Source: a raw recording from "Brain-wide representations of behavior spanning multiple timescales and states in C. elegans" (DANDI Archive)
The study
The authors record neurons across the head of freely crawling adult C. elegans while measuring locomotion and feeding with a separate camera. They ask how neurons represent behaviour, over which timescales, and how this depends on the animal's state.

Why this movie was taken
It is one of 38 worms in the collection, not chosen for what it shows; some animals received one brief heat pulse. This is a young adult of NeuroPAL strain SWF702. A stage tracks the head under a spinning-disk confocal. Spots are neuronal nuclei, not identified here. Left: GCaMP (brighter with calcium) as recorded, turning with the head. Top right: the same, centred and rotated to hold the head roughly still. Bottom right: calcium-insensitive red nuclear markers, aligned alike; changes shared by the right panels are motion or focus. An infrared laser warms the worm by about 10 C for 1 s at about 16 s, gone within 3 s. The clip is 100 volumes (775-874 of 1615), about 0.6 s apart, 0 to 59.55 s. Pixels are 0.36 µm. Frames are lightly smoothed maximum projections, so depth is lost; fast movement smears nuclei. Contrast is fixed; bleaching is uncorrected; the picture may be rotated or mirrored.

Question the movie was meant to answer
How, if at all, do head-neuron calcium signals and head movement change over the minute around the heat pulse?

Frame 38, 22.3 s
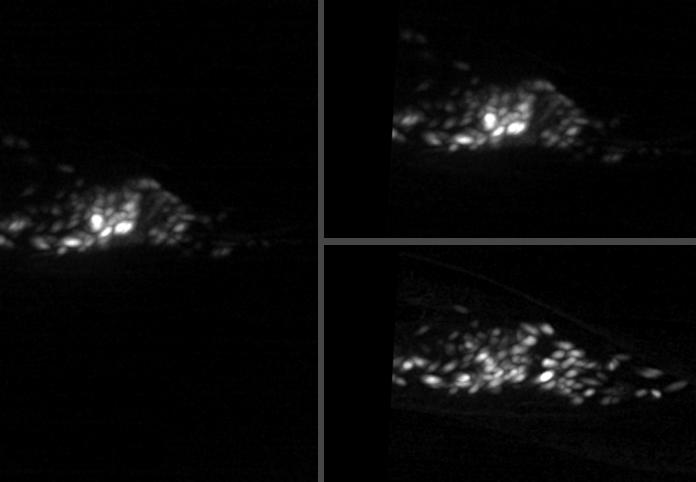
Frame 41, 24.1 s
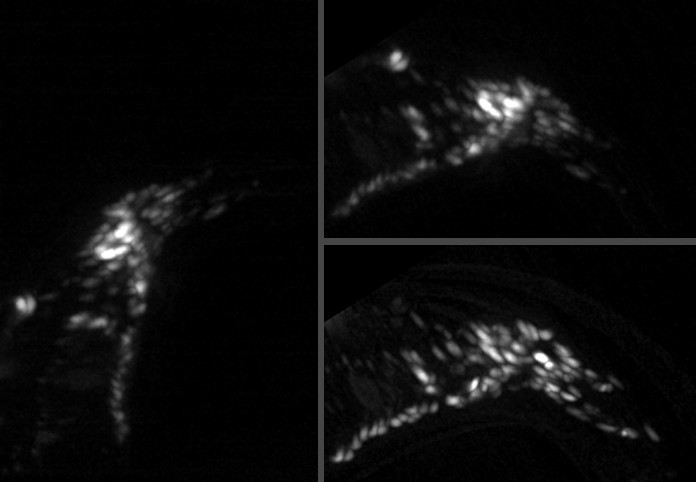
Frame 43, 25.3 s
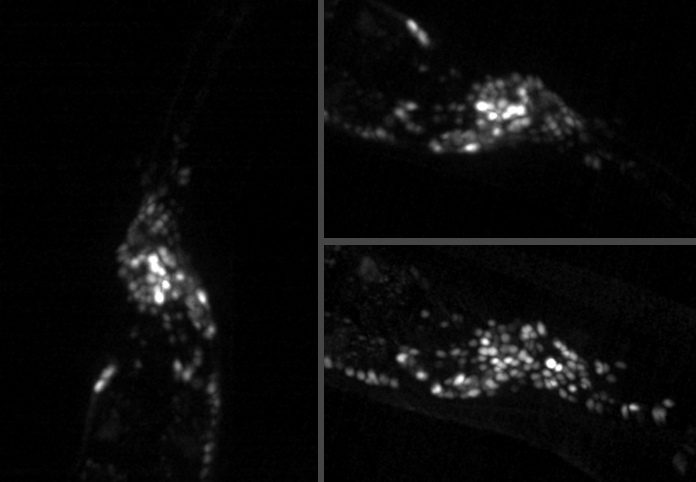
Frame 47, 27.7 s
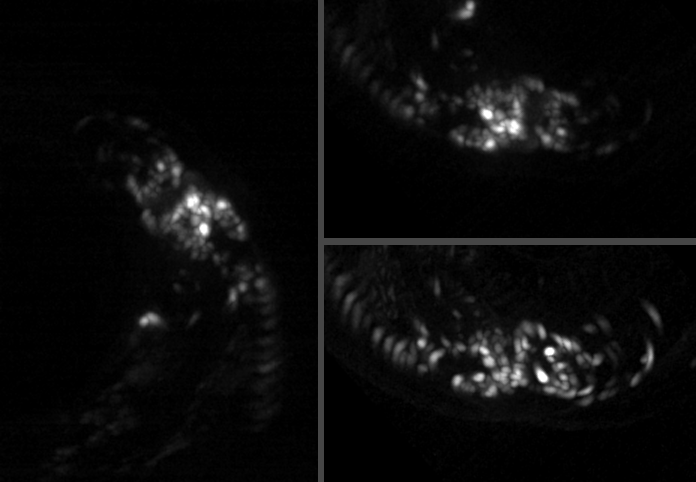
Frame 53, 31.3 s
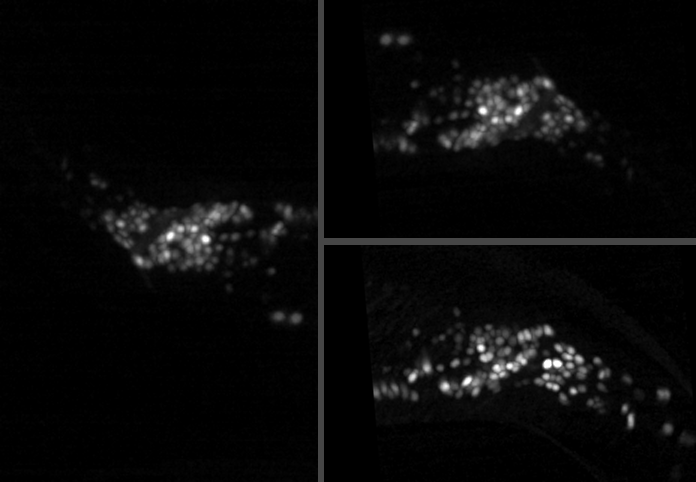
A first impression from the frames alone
A rear pair of cells surges abruptly in mid-reversal, 6 to 8 s after heat onset. Seen: the pair is dim at 22.3 s and about nine times brighter at 24.1 s. At 24.7 to 25.3 s it has a process trailing back, and it is down to about a third by about 30 s. It is nearly absent in red, and its neighbours change little. Inference: a large, fast calcium event locked to the deep cord-side bend or to sustained backing rather than to warming, which should have gone by about 19 s. The position suggests a left/right pair of posterior lateral or dorsal neurons, perhaps mechanosensory or proprioceptive (a guess), driven when the side opposite the cord is stretched. The similar bend at 12.6 s gave no obvious surge, so heat or reversal length may gate it. Similarly placed cells also brighten in two unheated worms, so heat is not required.

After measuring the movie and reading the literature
Probably non-neuronal neck cell flashes with calcium
In a crawling worm, two touching spots on the back side of the neck brightened about tenfold within two seconds and then faded; their place, shape and missing neuronal red label fit a known non-neuronal cell (the head mesodermal cell) better than a touch or stretch neuron, but neither the cell's identity nor what set it off could be tested here.

What could not be tested comes first. There is no cell label, depth stack, defecation record or resolved AVL signal here, the source paper could not be opened, and my contraction proxy failed. Identity and cause are therefore inferences.

What is seen is one event in the main movie. Two adjacent dorsal spots, dim but resolved up to 22.3 s, reach 830 at 24.1 s and 959 at 24.7 s from 80, then fall to 377 by 28.3 s and about 270 by 30 s. Onset falls in two volumes where the pair is out of frame or smeared. Nothing saturates and nearby dim cells do not follow. Red rises too, from 29 to 93-99; similar red/green slopes in two other worms (0.067, 0.065, 0.059) suggest leakage, but a fourth gives 0.13. A maximum projection hides depth and could merge cells, so focus may contribute; it cannot easily give the whole rise, since dividing out all of the red change still leaves about threefold.

The neuron reading is the weak part. Nearby dim cells carry red of 90-280 and the pair about 20. It lies near the dorsal wall with a process running back along it. Of five other worms, three have a bright green-only dorsal episode, two with abrupt onset: 45 to 471 and 113 to 648, each in one volume, both in forward crawling, one unheated. The third climbs over about 7 s. A fourth worm's candidate never exceeds 114, through a long reversal. In the fifth no cell was identified. So reversal and heat are not required; bend, reversal end and a contribution of heat remain open.

The nearest known result is the hmc spike of Choi et al.: twelvefold, half-decay 9.55 s, every 50 s, with AVL. HMC anatomy fits. I put hmc at about 0.7, and a defecation-cycle trigger given that at about 0.5.

Several measurements go against it: two spots about 4-7 µm apart where one hmc is expected; half-decays of about 3.5, 8 and 13 s; second rises after 25-31 s; a gradual rise in one worm; and a third green-only cell in the main worm that stays silent, so missing red alone does not identify the surging cell. Neurons without red label stay at about 0.2.

What is left as new is small: probable hmc spikes within a head-neuron dataset, and an unexplained doublet in one worm, perhaps a surviving sister hmc (normally one of two dies). The depth stacks, AVL traces and behaviour video would decide.

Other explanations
(1) A pair of posterior lateral or dorsal neurons (e.g. BDU, ALM, SDQ), mechanosensory or proprioceptive: about 0.2. For: two neuron-sized spots. Against: almost no red; near the dorsal edge rather than mid-lateral; single spots in the 3 other worms with an episode.
(2) Bend as trigger: no surge at the 12.6 s bend (117, against 76-121 baseline), but that is 1 bend; curvature was not measured, so bend is not excluded.
(3) Reversal as trigger: not needed (2 of 3 abrupt onsets, main movie included, in forward crawling: 24.1 s in 16049383, 43.3 s in 16049369) and not sufficient (candidate in 16049371 at most 114 throughout, including a reversal from 16.9 to 28.3 s). In 16049383 the surge began about 1 s after a reversal ended, so a link to reversal end is open.
(4) Warmth: not needed (2 of 5 others are unheated with an episode). A contribution is open: 2 of 4 heated worms surge at 22.3-24.1 and 23.5-24.1 s.
(5) Focus, motion or field of view: about 0.04. The pair was seen dim before. If the whole 3-4x red rise were focus, a green rise of about 3x would remain.
(6) Coelomocyte, gut nucleus or another non-neuronal cell: about 0.06. Against: thin dorsal processes and fast kinetics.

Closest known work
Nearest: PMC10349088 (opened, passages), Choi et al. 2023. hmc calcium spikes about every 50 s with AVL and neck contraction, mean 12-fold, half-decay 9.55 s, dorsal and ventral processes. Same: place, processes, amplitude. Differs: variable decay, two spots, no 50 s spacing, AVL and defecation not scored. What is left as new is small: apparent hmc spikes inside a head-neuron recording of a crawling worm, and the two spots.
PMC12377808 (opened, passages): HMC body dorsomedial above the posterior bulb, short anterior and long dorsal posterior process. Same anatomy; no calcium imaging in the passages read.
PMC10917506 (opened, passages): two hmcs are born, one dies. Bears on the two spots; no surviving second hmc in the passages read.
PMC13277833 (opened, passages): same GCaMP array; nociceptor stimulation lowers feeding and defecation; no hmc found.
Abstract only: PMC6540470 (same lineage fact); PMC4657007 (locomotion coupled to the 50-60 s defecation cycle); PMC9120479 (AVL and DVB spikes).

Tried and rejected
- Out of focus or absent before the surge: rejected, the pair is seen dim up to 22.3 s.
- Closing the onset gap with the unrotated panel: failed, the pair is off the edge or smeared in frames 39-40.
- "Red unchanged": withdrawn; it rises 3-4x, probably green leakage.
- Anterior-contraction proxy: dominated by bending, uninformative.
- In 16049369 the bright cell before 43 s also carries red (G 400-600, R 180-230) and was not counted.
- In 16049375 automated green-only hits up to 386 lie at the ganglion edge or are scattered, with no consistent dorsal cell.
- In 16049371 bright hits at frames 45 and 47 in a check are ventral cells; the green/red >2 search gives a maximum of 114.
- Red readings of 264 at some frames are the panel divider.

